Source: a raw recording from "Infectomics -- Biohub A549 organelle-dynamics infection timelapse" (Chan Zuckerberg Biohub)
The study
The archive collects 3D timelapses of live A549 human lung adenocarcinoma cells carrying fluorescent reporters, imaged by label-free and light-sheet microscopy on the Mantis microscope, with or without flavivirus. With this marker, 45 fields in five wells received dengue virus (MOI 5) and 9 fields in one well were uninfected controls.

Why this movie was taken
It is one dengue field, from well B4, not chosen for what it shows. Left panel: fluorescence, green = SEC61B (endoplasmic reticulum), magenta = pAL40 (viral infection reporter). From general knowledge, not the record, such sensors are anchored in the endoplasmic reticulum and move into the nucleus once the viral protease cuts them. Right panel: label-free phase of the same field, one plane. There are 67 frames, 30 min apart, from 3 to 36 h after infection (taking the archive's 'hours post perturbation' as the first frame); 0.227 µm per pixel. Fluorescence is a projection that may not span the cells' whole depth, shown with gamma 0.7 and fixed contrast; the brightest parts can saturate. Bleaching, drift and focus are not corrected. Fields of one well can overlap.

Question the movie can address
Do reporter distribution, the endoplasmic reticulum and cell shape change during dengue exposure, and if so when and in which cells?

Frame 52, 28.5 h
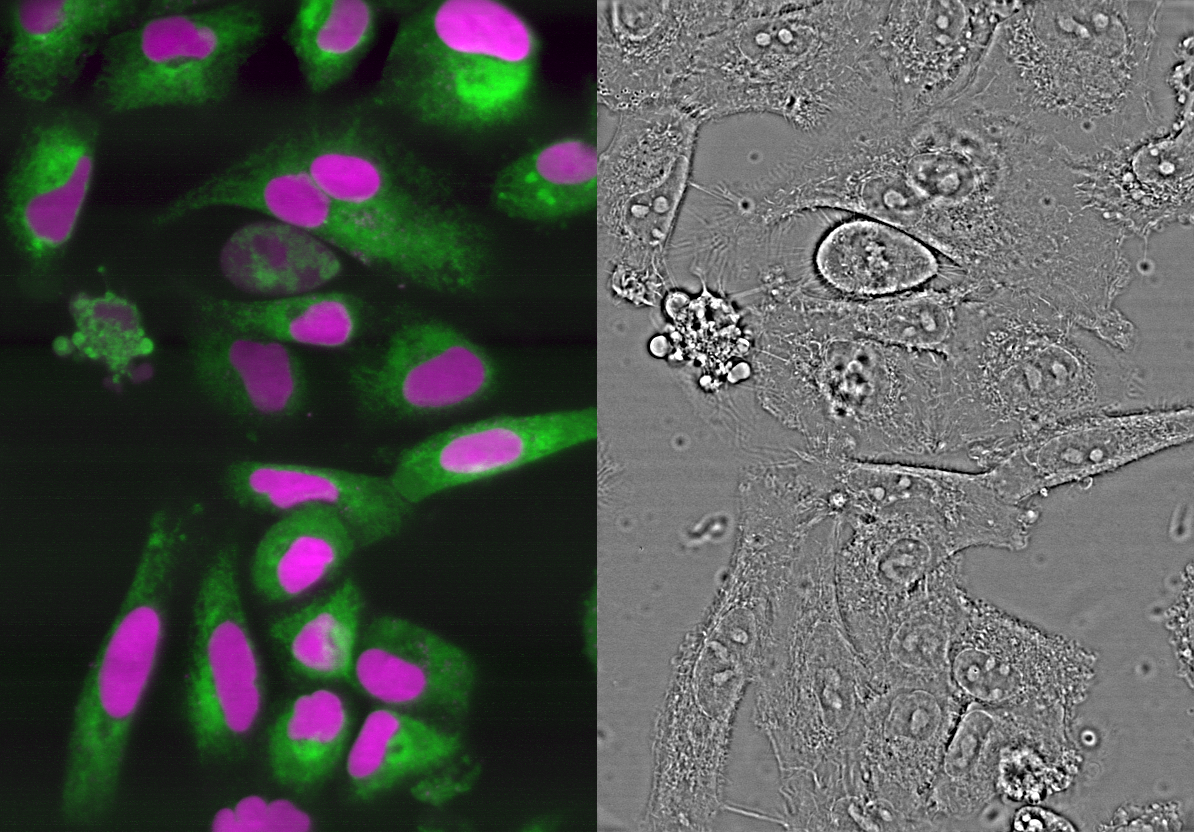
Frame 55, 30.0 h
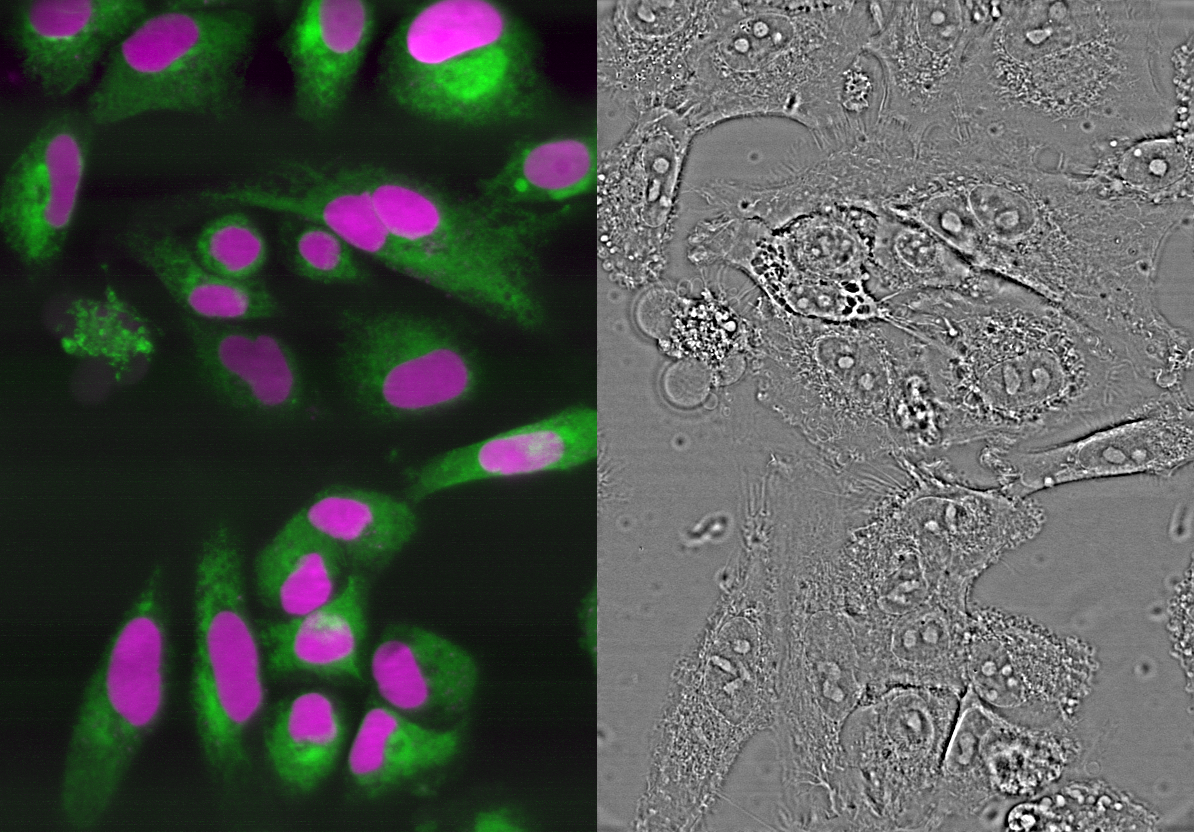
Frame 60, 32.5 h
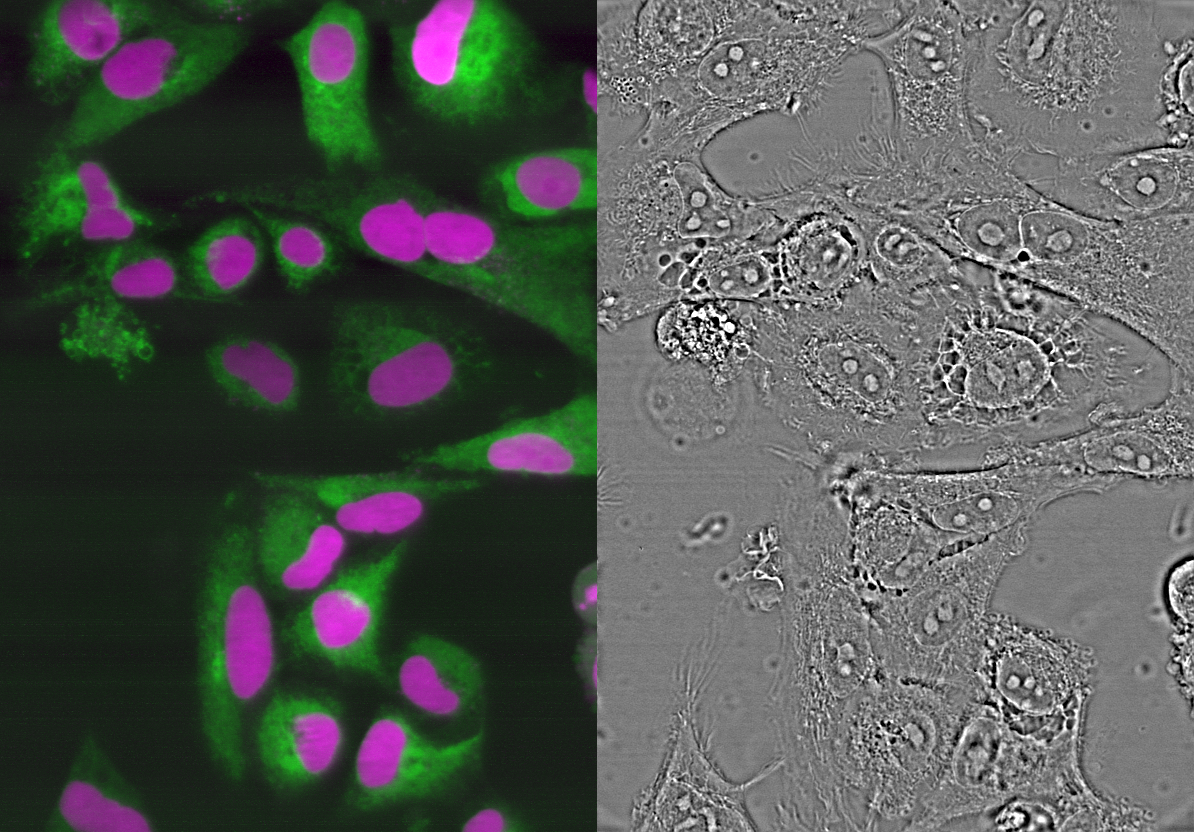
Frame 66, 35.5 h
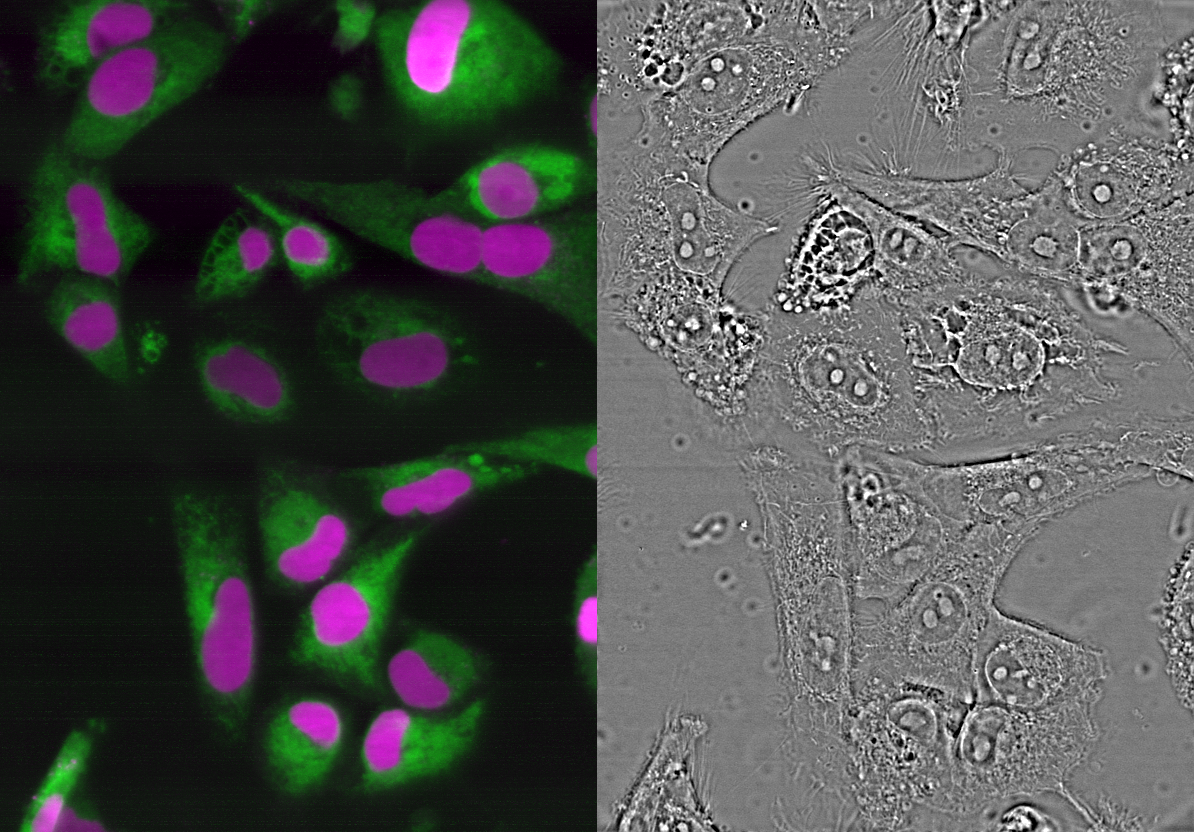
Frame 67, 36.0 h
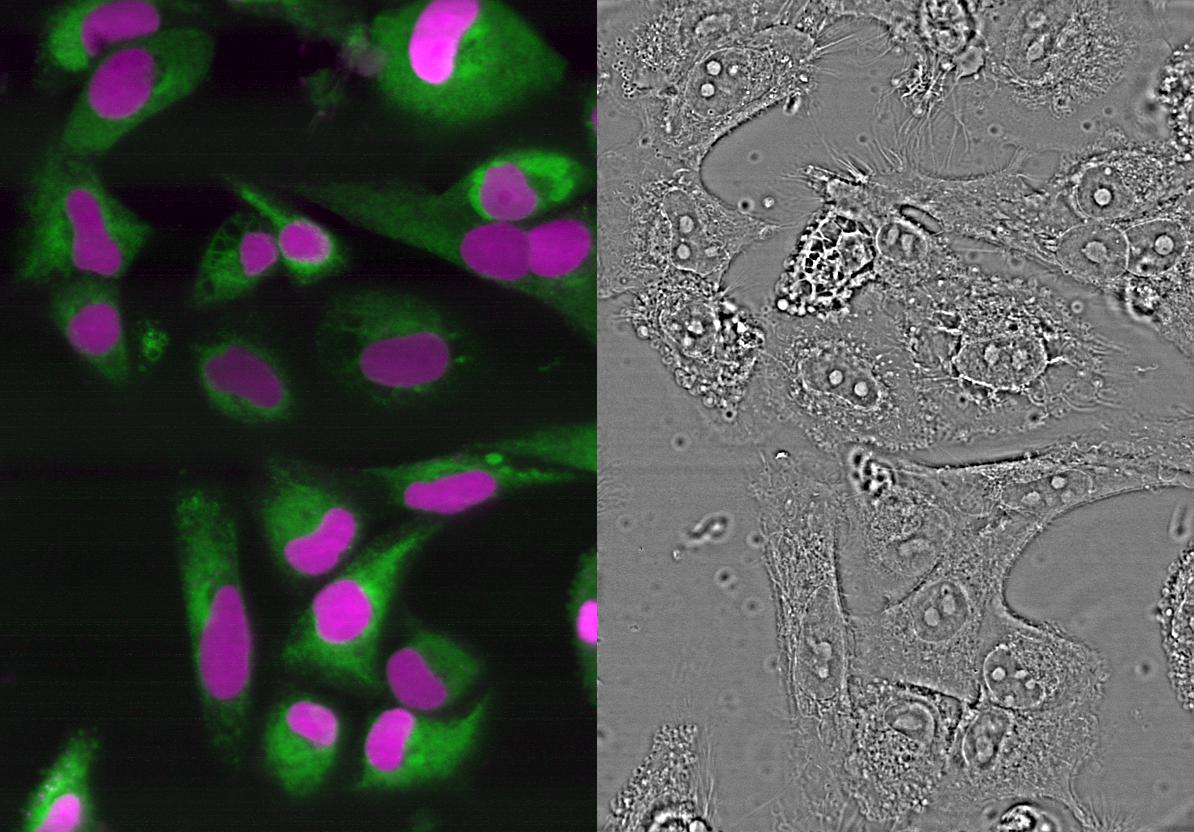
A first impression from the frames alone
Reversible foamy vacuolation opens SEC61B into a mesh and differs between sisters. Seen: vacuoles appear by 29.5 to 30 h in one small cell, which clears by 33 h. A ring of vacuoles surrounds the nucleus of the large flat cell from about 31 h. One 29 h daughter becomes foamy, with SEC61B walls around dark gaps, while its sister stays clear. Established: Zika can cause ER-derived vacuoles in other cells (PMC6971992). Inference: either swollen ER lumen bounded by SEC61B, or swollen endosomes pushing the ER aside. Reversal without death would argue against a simple terminal process.

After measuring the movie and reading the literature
Dengue-exposed cells turn foamy, and some clear
About a day after dengue virus was added, some lung cells filled with fluid-looking bubbles that opened their endoplasmic reticulum into a honeycomb; of nine such cells followed, five lost the bubbles within about one to four hours, but only three of those five still looked spread and healthy when last seen, and no foamy cell was found in two uninfected fields from one well.

Three tests the strong reading needs cannot be run on these data: a luminal ER or endosome marker, a viral inhibitor or second control well, and fate beyond 36 h. What follows is narrower.

Late in dengue exposure, some A549 cells develop clear, fluid-looking compartments that split SEC61B-marked endoplasmic reticulum into a honeycomb. In the main field a small cell rose from 2 vacuoles at 29.5 h to 8-12 and fell to zero at 33 h, though a few SEC61B holes lingered half an hour more. A large flat cell rose from 1-3 to 18 and fell only to 7. One daughter of the 29 h division reached 17 while its sister stayed at 0-4; that is a single pair. Phase (one plane) and SEC61B (projection) agree, and a neighbouring flat cell stayed clear, so focus or projection is an unlikely cause.

Foamy cells occur in 4 of 4 dengue fields and 0 of 2 uninfected fields. In shuffled crops I called 17 of 47 dengue and 0 of 15 control candidates vacuolated. Against this, blinding was imperfect, the raw automated count rose late in one control above every dengue field, and both controls share one, denser well. A viral link is likely, not shown.

Of nine foamy cells followed, five cleared within about 1-4 h. Three of those were still spread when last seen: two in the main field and one in A4. One in B3 rounded up and detached 1.5 h after clearing, and one in A4, with almost no reporter, condensed its ER afterwards. Four had not cleared by 36 h. Clearing therefore happens, but the first reader's inference that it argues against a terminal process is not supported in general.

The membrane's identity is open. Walls run into the nuclear rim and some outward loops have a SEC61B edge, which leans slightly toward swollen ER. But ER squeezed between swollen endosomes looks similar: in BK polyomavirus infection the vacuoles were Rab7 and LAMP1 positive with luminal ER between them. That paper also found late vacuoles mainly beside lysed cells; two of our cells sit beside corpses, and I did not test this.

The nearest known result opened is a review describing Zika-induced, ER-derived vacuoles leading to paraptosis-like death. What remains as new is that dengue-exposed epithelial cells show the state live and that five of nine lost it. I did not find that in print in my searches. It is a new case of a known kind.

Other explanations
1. Swollen endosomes, lysosomes or macropinosomes displacing ER (about 45%). For: smooth, rounded, phase-dark, gone in hours; same geometry in PMC11581322. Against: SEC61B edge on some outward loops (weak). Untested.
2. Bystander response to lysed neighbours (about 25% as contributor). For: main small and flat cells lie by corpses. Against: the A4 central cell foamed before its neighbour died. Proximity not measured.
3. Early stage of dying (about 35% for some cells). For: 2 of 5 cleared cells detached or condensed soon after. Against: 3 of 5 did not within the movie.
4. Light, culture or density stress (about 25%). For: the only control well is denser. Against: 0 of 2 control fields under the same imaging.
5. Focus, projection or display (under 3%). Against: single-plane phase and projected SEC61B agree, and neighbours are unaffected.
6. Protease activity as trigger: untested. One A4 foamy cell has almost no reporter anywhere; it may not express it or may not be infected.

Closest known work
NEAREST OPENED: PMC6971992, review of Zika and the ER, citing Monel 2017 (EMBO J, not opened) for time-lapse and EM of ER-derived vacuoles ending in paraptosis-like death. Same: flavivirus, large vacuoles. Differs: Zika, origin shown by EM, described as lethal. Left as new: dengue, A549, SEC61B live, and clearance in 5 of 9 followed cells.
PMC7508361 (opened): Zika in human myoblasts, vacuolation with caspase-independent damage; fixed EM.
PMC9640912 (opened in passages): live dengue protease and ER reporter in U2OS; returned passages report ER signal rise, not vacuoles.
PMC10754076 (opened by word search): live flavivirus ER clustering; no match for 'vacuol'.
PMC11581322 (opened): BK polyomavirus, transient endolysosomal vacuoles in a fraction of cells, ER between them. Same: transient, partial. Differs: virus family, kidney cells, linked to massive uptake.
PMC8121593 (abstract only): dengue exposure vacuolates blood monocytic phagocytes.
PMC9555206 (abstract only): heparin blocks Zika-induced vacuoles in neural progenitors.

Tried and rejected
Results against the reading:
- Whole-field phase blob count cannot separate vacuoles from debris and edges.
- Whole-field SEC61B hole plus phase void count also rises late in a control: other8 40.6 per frame at frames 63-67, above every dengue field at that stage (33.2-35.4).
- Loose clusters (at least 4 hits) occur in controls too: 6 and 9 episodes against 11-13 in dengue. Only the stricter cut (at least 6) separates: 0 and 0 against 4, 2, 5, 2; it also catches debris, and was chosen after seeing the data.
- Shuffled crops: I had already seen some cells and controls look denser, so blinding was imperfect.
- Two B3 crops at frames 9 and 18 (7 and 11.5 h) were 'maybe', so strictly late onset is not secure.
- The phase counter missed the lower-right cell.
- Lumen/wall ratio does not separate ER dilation from displacement.
Not done: proximity to corpses, per-cell frequency, well A3, two other controls.
Excerpting and projection: SEC61B is projected and phase is one plane, so vacuoles could leave the phase plane; SEC61B mesh was lost as well, apart from residual holes in the small cell. Projection softens hole contrast and may hide small vacuoles. Sampling is every 30 min; durations are that coarse.

